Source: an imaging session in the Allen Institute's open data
# Half a millimetre of spout: motor cortex cells that follow the outcome while the trained neuron fails to learn

A neuron in a mouse's motor cortex was put in charge of a water spout. When it fired gently, the spout crept just into range. When it fired hard, the spout overshot and stopped half a millimetre to a millimetre closer to the mouth. The mouse got the same water either way and began licking at nearly the same rate. Yet a second neuron treated these as different events. It typically quadrupled its fluorescence after the closer arrivals and barely stirred after the others.

A third neuron stayed active through runs of failure and shut off at reward. A fourth rose in the last two seconds before the trial's deadline. The neuron in charge, the only one whose activity paid, showed no lasting improvement in 24 minutes. The session thus shows a patch of cortex whose cells tracked how trials ended, probably through the mouse's movements and state, while the reinforced activity itself did not grow.

## The circuit and the task

Layer 2/3 of motor cortex combines sensory and thalamic input with dense local connections, and feeds the deeper neurons that carry commands out of the cortex. Here 21 hand-picked cells were followed 125 micrometres deep in the primary motor cortex of a six-month-old, head-fixed female mouse. Her excitatory neurons made GCaMP6s, a slow calcium indicator that brightens with firing. Activity is given as the percentage rise above a cell's resting fluorescence.

Each trial began with the spout withdrawn and a tone. Whenever one chosen cell, the conditioned neuron, exceeded a threshold, the spout stepped forward, and brighter signals made it step faster. If it travelled 6 mm within 10 seconds, a lick released water. The next trial waited until the conditioned neuron had been quiet for half a second. The mouse succeeded on 48 of 105 trials.

Unusually, every trial was followed by a pulse of blue light, typically lasting 2.4 seconds, during which the cells could not be seen. It came at the deadline or about two seconds after water, and its purpose is not recorded. There was no running wheel, and licking and brain displacement are the only measures of movement available. All measurements below come from this one session.

## The conditioned neuron won rewards without improving

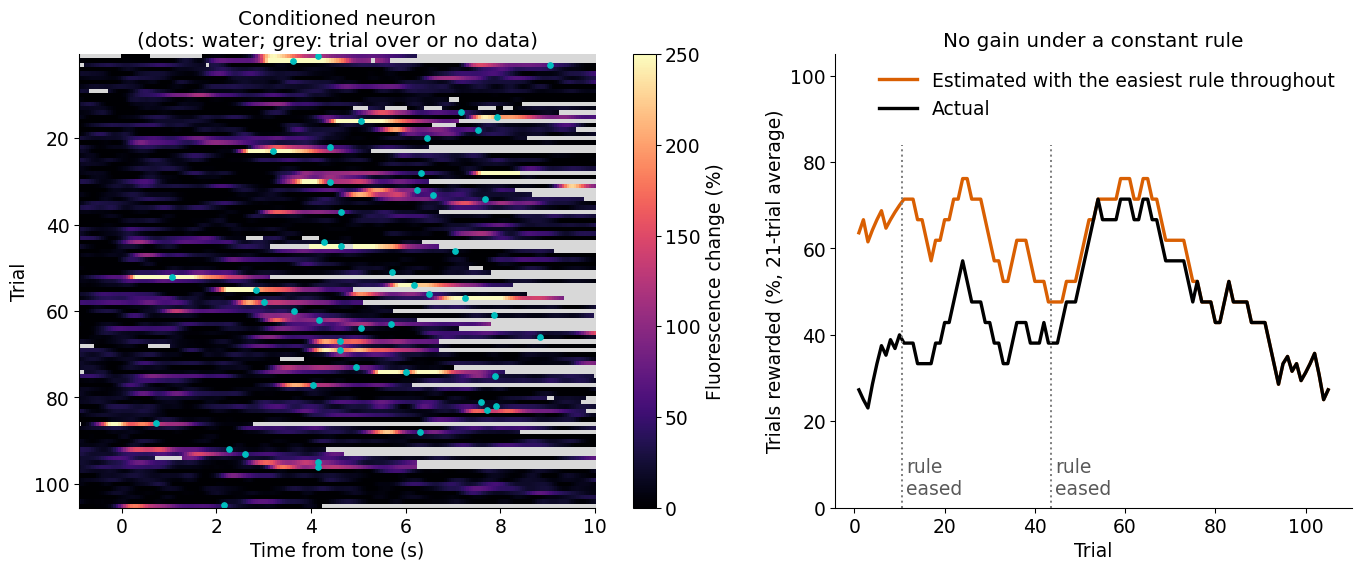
The conditioned neuron worked in brief, irregular bursts. Its median peak was about 200% on successful trials and 70% on failures. The bursts rarely followed straight on the tone, and 36 of the 48 successes came between 4 and 8 seconds into the trial.

At first sight the mouse learned. Success rose from 37% over the first 43 trials to 65% over the next 31, before falling to 39% in the last 31. But the experimenter eased the rule twice, lowering the threshold after about trial 10 and again after about trial 43. Had the final, easiest rule applied throughout, the activity of the first 43 trials would have earned water an estimated 63% of the time. The remaining trials score 53% by the same estimate, or 66% after allowing for the slow dimming of the cell. The easier rule is enough to explain the gain.

The neuron's own activity agrees. Bursts that at least doubled its fluorescence came 3.0 times a minute in a four-minute recording before the task. During trials they came 4.5, 3.9 and 3.0 times a minute in successive thirds of the session. Mean activity showed no trend over the first 40 trials or over all 105 (rank correlations −0.10 and −0.08).

This departs from the average result. Across mice on this task, the conditioned neuron's response grows about 2.2-fold by trial 40, although sessions vary widely (Daie and colleagues, bioRxiv 2026, PMC12991118). Here the cell probably went on answering inputs it already had, and the mouse collected water whenever those inputs were strong enough.

## Its bursts were largely its own

As the spout arrived, the conditioned neuron stood on average 109% above its level before the tone. The shared signal, meaning the median of the 17 cells not singled out in this account, rose by only 9%. Some such gap is guaranteed, since this cell's activity defines the moment of arrival. Still, its median correlation with the other cells across the session was just 0.05, and none exceeded about 0.2. Winning a trial did not involve a large wave of firing through the sampled cells.

Its weak partnerships were partly in place already. Its pattern of correlations with the 20 other cells was similar before and during the task (correlation 0.74), though this falls to about 0.5 without one seven-second episode in the earlier recording. Two of its three closest partners in the task were among the top three beforehand even without that episode. Stable common input or existing local connections would produce this, although shared movement or background fluorescence could contribute. A sample this small could easily miss changes among the hundreds of other neurons nearby.

## A drinking cell distinguished two kinds of identical reward

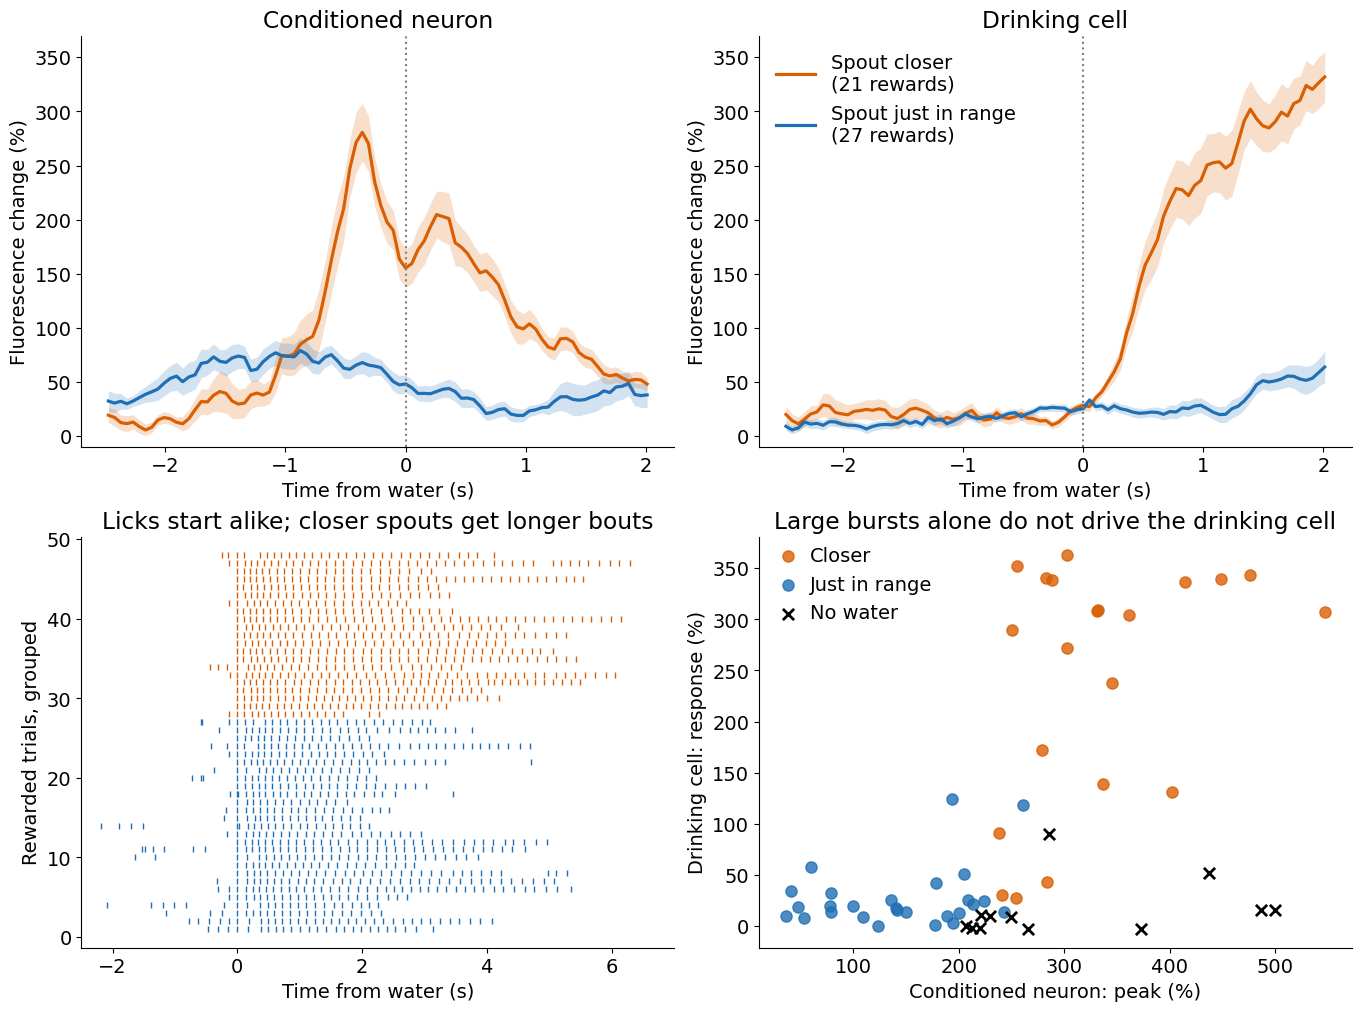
The spout moved in steps of 0.55 mm, so its position can be inferred by counting them. On 27 rewarded trials it took the minimum eleven steps. On the other 21, a strong burst drove it at least one step further. This accident of the apparatus delivered the same reward at slightly different distances.

One neuron, here called the drinking cell, separated the two cases sharply. Between 0.5 and 1.5 seconds after water, its median response was 299% with the closer spout and 17% with the farther one (p < 0.000001). Its response alone identified the type of arrival on 41 of 48 held-out trials. It began to climb within about 0.3 seconds of the water and was still climbing at 2 seconds, which implies sustained firing. Apart from the conditioned neuron, no other cell showed a comparable difference.

The amount of licking does not explain this. The mouse made 16.4 licks in the first two seconds with the closer spout and 15.7 with the farther one. Nor did the cell respond much to licks made before the spout was in range. The manner of licking did differ. With the closer spout each contact lasted longer, 51 against 44 milliseconds, and the bout ran on for 4.2 against 3.0 seconds. The brain also shifted about one micrometre less sideways, which hints at a different effort of the jaw or tongue. That shift is small beside a cell body, and depth did not differ, so image motion is an unlikely source of a fourfold brightening in one cell.

Three explanations compete. The cell might follow the mechanics of drinking at a particular distance. It might be driven by the conditioned neuron, whose peak predicted its response well (rank correlation 0.74). Or it might signal surprise, since the closer arrivals were also faster and less often preceded by anticipatory licks.

The conditioned neuron alone was not enough. The drinking cell stayed flat while that neuron peaked, about 0.4 seconds before water, and rose only once the tongue made contact. That is too late for simple direct excitation. Twelve large bursts, of 200% to 500%, also came with no water, before the task or between trials. After these the drinking cell's median level was just 9%.

Surprise is harder to exclude, but the evidence leans towards drinking. Spout position still predicted the response after allowing for burst size, approach speed and lick count (partial correlation 0.51). The seven farther arrivals with no anticipatory lick drew a median response of only 26%.

The cell is not a pure distance detector either. It responded weakly on three of the closer arrivals, and it fired strongly six times when the tongue had not touched the spout for at least two seconds. After farther arrivals it often became active late, and the longer the mouse kept licking, the brighter it was when the next trial began (correlation 0.58). My guess is that it follows a particular tongue or jaw action, used at once when the spout is close and only later when it is far. Neurons in the tongue and jaw region of mouse motor cortex are known to encode lick direction (Neuron 2019, PMC6859494), so such sensitivity is plausible.

The wider lesson is that the conditioned neuron could shape another cell's activity by way of the outside world. A route through spout, tongue and sensory feedback would make two neurons look connected even if no synapse joined them. Indeed, their correlation fell from 0.17 to 0.09 when drinking and its aftermath were left out.

## A waiting cell stayed on until reward

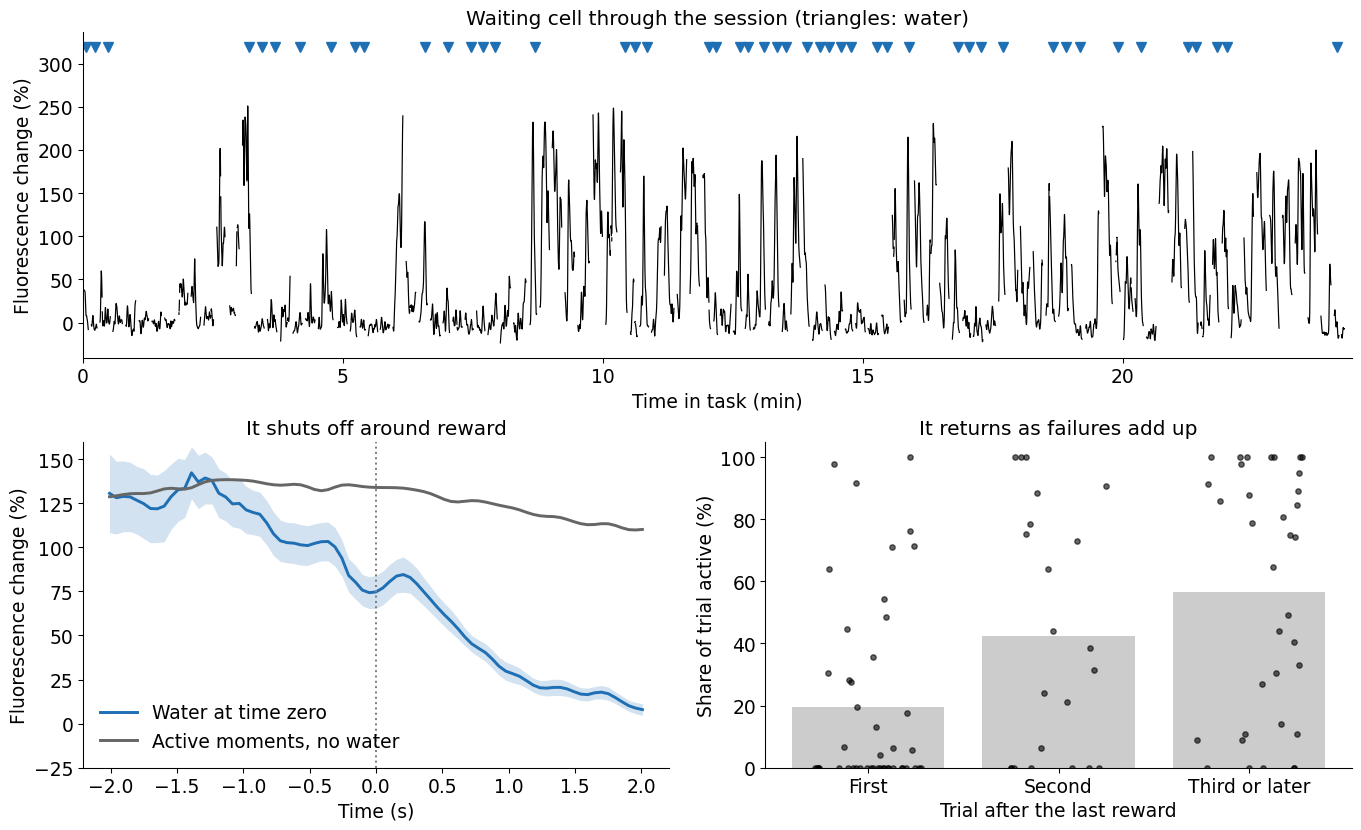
Most of the cells fired in sparse, brief events. One, the waiting cell, instead entered long active spells that could span several trials. It spent 38% of trial time more than 50% above rest, whereas no other cell exceeded 14%. It also tended to be either off or on: it was active for less than a tenth of the trial on 46 trials, and for more than seven tenths on 32.

Reward ended these spells. The cell was active just before 17 of the rewards, and on all 17 it lost more than half its signal by two seconds after the water. On average it fell from 121% to 14%. From similarly active moments in unrewarded trials it slipped only from 135% to 111%, and halved in fewer than a third of cases. Given the slowness of the indicator, the fall after reward suggests that firing nearly stopped. The decline began up to a second before the water, so the approaching spout or the preparation to lick may start it.

The suppression outlasted drinking. The cell was active for 19% of the first trial after a reward, 43% of the second and 57% of later ones. Its level just before a tone therefore carried the previous trial's outcome, at 13% after success against 57% after failure (p ≈ 0.01 against time-shifted trial sequences). The brain too was still displaced, by about a micrometre, at the tone after a reward, so posture may have carried the outcome as well. Allowing for displacement removed about a third of the previous outcome's effect on the cell.

Some neurons in monkey motor and premotor cortex are known to fire more when a trial goes unrewarded (PLoS One 2016, PMC5001708). But this cell is not simply counting failures. It was active 55% of the time before the task began. It then went nearly quiet, active for 12% of the first third of the session and staying mostly off until near the end of a run of ten failures. It returned to 47% and 51% in the later thirds. The thirds held similar numbers of rewards: 15, 19 and 14.

A better guess is that it marks an idle state or posture, which reward interrupts and which becomes more common as thirst or arousal wanes. Local inhibition recruited during licking could supply the quick shut-off, and a slower change of state the long recovery. The state had no clear cost to performance. The mouse won 38% of trials that began with the cell on and 49% of the rest, a difference within chance. No cell's activity before the tone reliably predicted success.

## A weak shared signal marked the tone and the spout's arrival

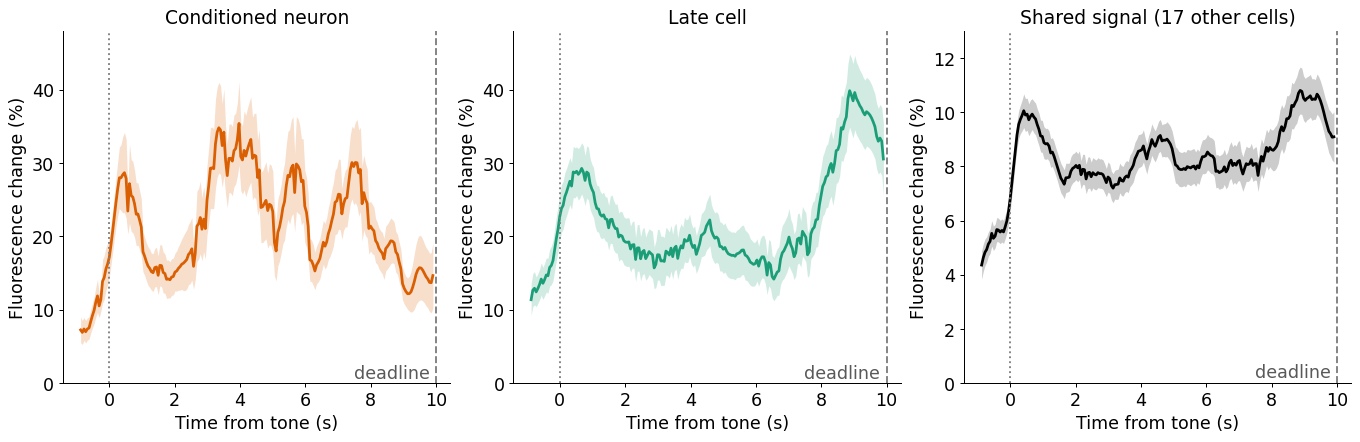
The figure follows all trials from the tone until the spout arrived or time ran out. At the start of a trial, 12 of the 21 cells brightened reliably, and the shared signal rose by about 5% within a second. The spout began to withdraw just 0.2 seconds before the tone, so either could be the trigger. The rise was not recovery from the blue light, because it also appeared on the 12 trials that started more than three seconds after the light ended.

Fourteen cells brightened as the spout arrived. The same cells tended to favour both moments (rank correlation about 0.6 on separate trials, leaving out the conditioned, drinking and waiting cells). Then, one to two seconds into drinking, 18 of the 21 cells fell back and the shared signal returned to its level before the tone, although the tongue was working at around eight licks a second. This patch was therefore more engaged by the start of events than by steady licking, which makes the drinking cell all the more exceptional.

These counts probably overstate how many neurons fired. With the shared signal removed, only two or three cells kept a reliable tone response and about five an arrival response. Much of the common rise probably comes from the mesh of axons and dendrites around the cell bodies, carrying input related to alerting or movement. Movement signals are widespread in the mouse brain and especially strong in motor regions (Nature Neuroscience 2025, PMC12779545).

The shared tone response depended on the previous trial. It was 7.0% after a reward and 2.7% after a failure (p < 0.001). A freshly rewarded mouse may be more alert, or may react to the spout leaving its mouth. The response also shrank late in the session, at 5.8%, 5.4% and 2.8% in successive thirds. But more than half of that drop came from a higher level before the tone, and it was borderline once the previous outcome was allowed for (p = 0.06), so it is weak evidence of habituation.

## A late cell rose just before the deadline

On failed trials, no programmed signal warned that time was running out. Nevertheless one neuron, the late cell, began to climb at about 7.5 seconds and peaked at 9 seconds, going from about 17% to 40%. It was higher late than in mid-trial on 43 of the 57 failures (p < 0.0001), and it had the largest late rise of any cell in both odd and even failures. Six other cells rose more weakly, and the shared signal gained 3%. The conditioned neuron showed a borderline rise of about 10 percentage points at 7 to 8 seconds. This had largely faded by the late cell's peak, and only two successes came after 8 seconds.

Failures are a biased sample, since trials with early activity tend to end in reward. But the late cell's rise remained when every trial still in progress was counted. The mouse touched the spout in the second half of only two failures. The rise shrank from 22 to 16 percentage points after allowing for spout steps, licks and brain displacement, and to 13 after removing the shared signal.

Two results count against a pure clock. The cell also brightened at the start of trials, and it reached about 50% as the spout arrived, even on arrivals within the first six seconds. And on the 15 failures with no late spout step or lick, the rise was only 4 points and not reliable. Those may be trials on which the mouse was least active, or the cell may respond to spout movement more strongly late in a trial.

The rise was already full-sized in the first ten failures, so it was probably not learned that day. Mouse frontal cortex ramps up before timed movements (Nature 2025, PMC12851927). My guess is that the cell follows movement or alertness, and that the mouse knew the trial's length from earlier experience and moved or braced before the deadline, or before the light that always followed it.

## What remains open

Why did reward fail to strengthen the conditioned neuron? The mouse was responsive, licking a median of 0.08 seconds after the spout arrived, and nearby cells plainly changed at reward. The cell may simply have been hard to recruit, or its early rewards too scarce. The published task sets the threshold at a cell's median spontaneous fluorescence, whereas this cell's spontaneous signal exceeded its starting threshold only about 16% of the time.

The blue light is another candidate. Other experiments use repeated blue light to activate an inhibitor of CaMKII, an enzyme needed for synaptic strengthening (eLife 2022, PMC8901170). Such a treatment could leave existing responses intact while blocking new learning. That is only a guess. This mouse had received brain injections, but their contents are not listed, the light could have been a control, and there were no light-free trials for comparison.

The drinking cell offers a more direct test. If the spout approached at one speed and stopped at either distance regardless of neural activity, a cell that follows the mechanics of drinking should keep its preference, and a cell that needs a burst or a sudden arrival should lose it.

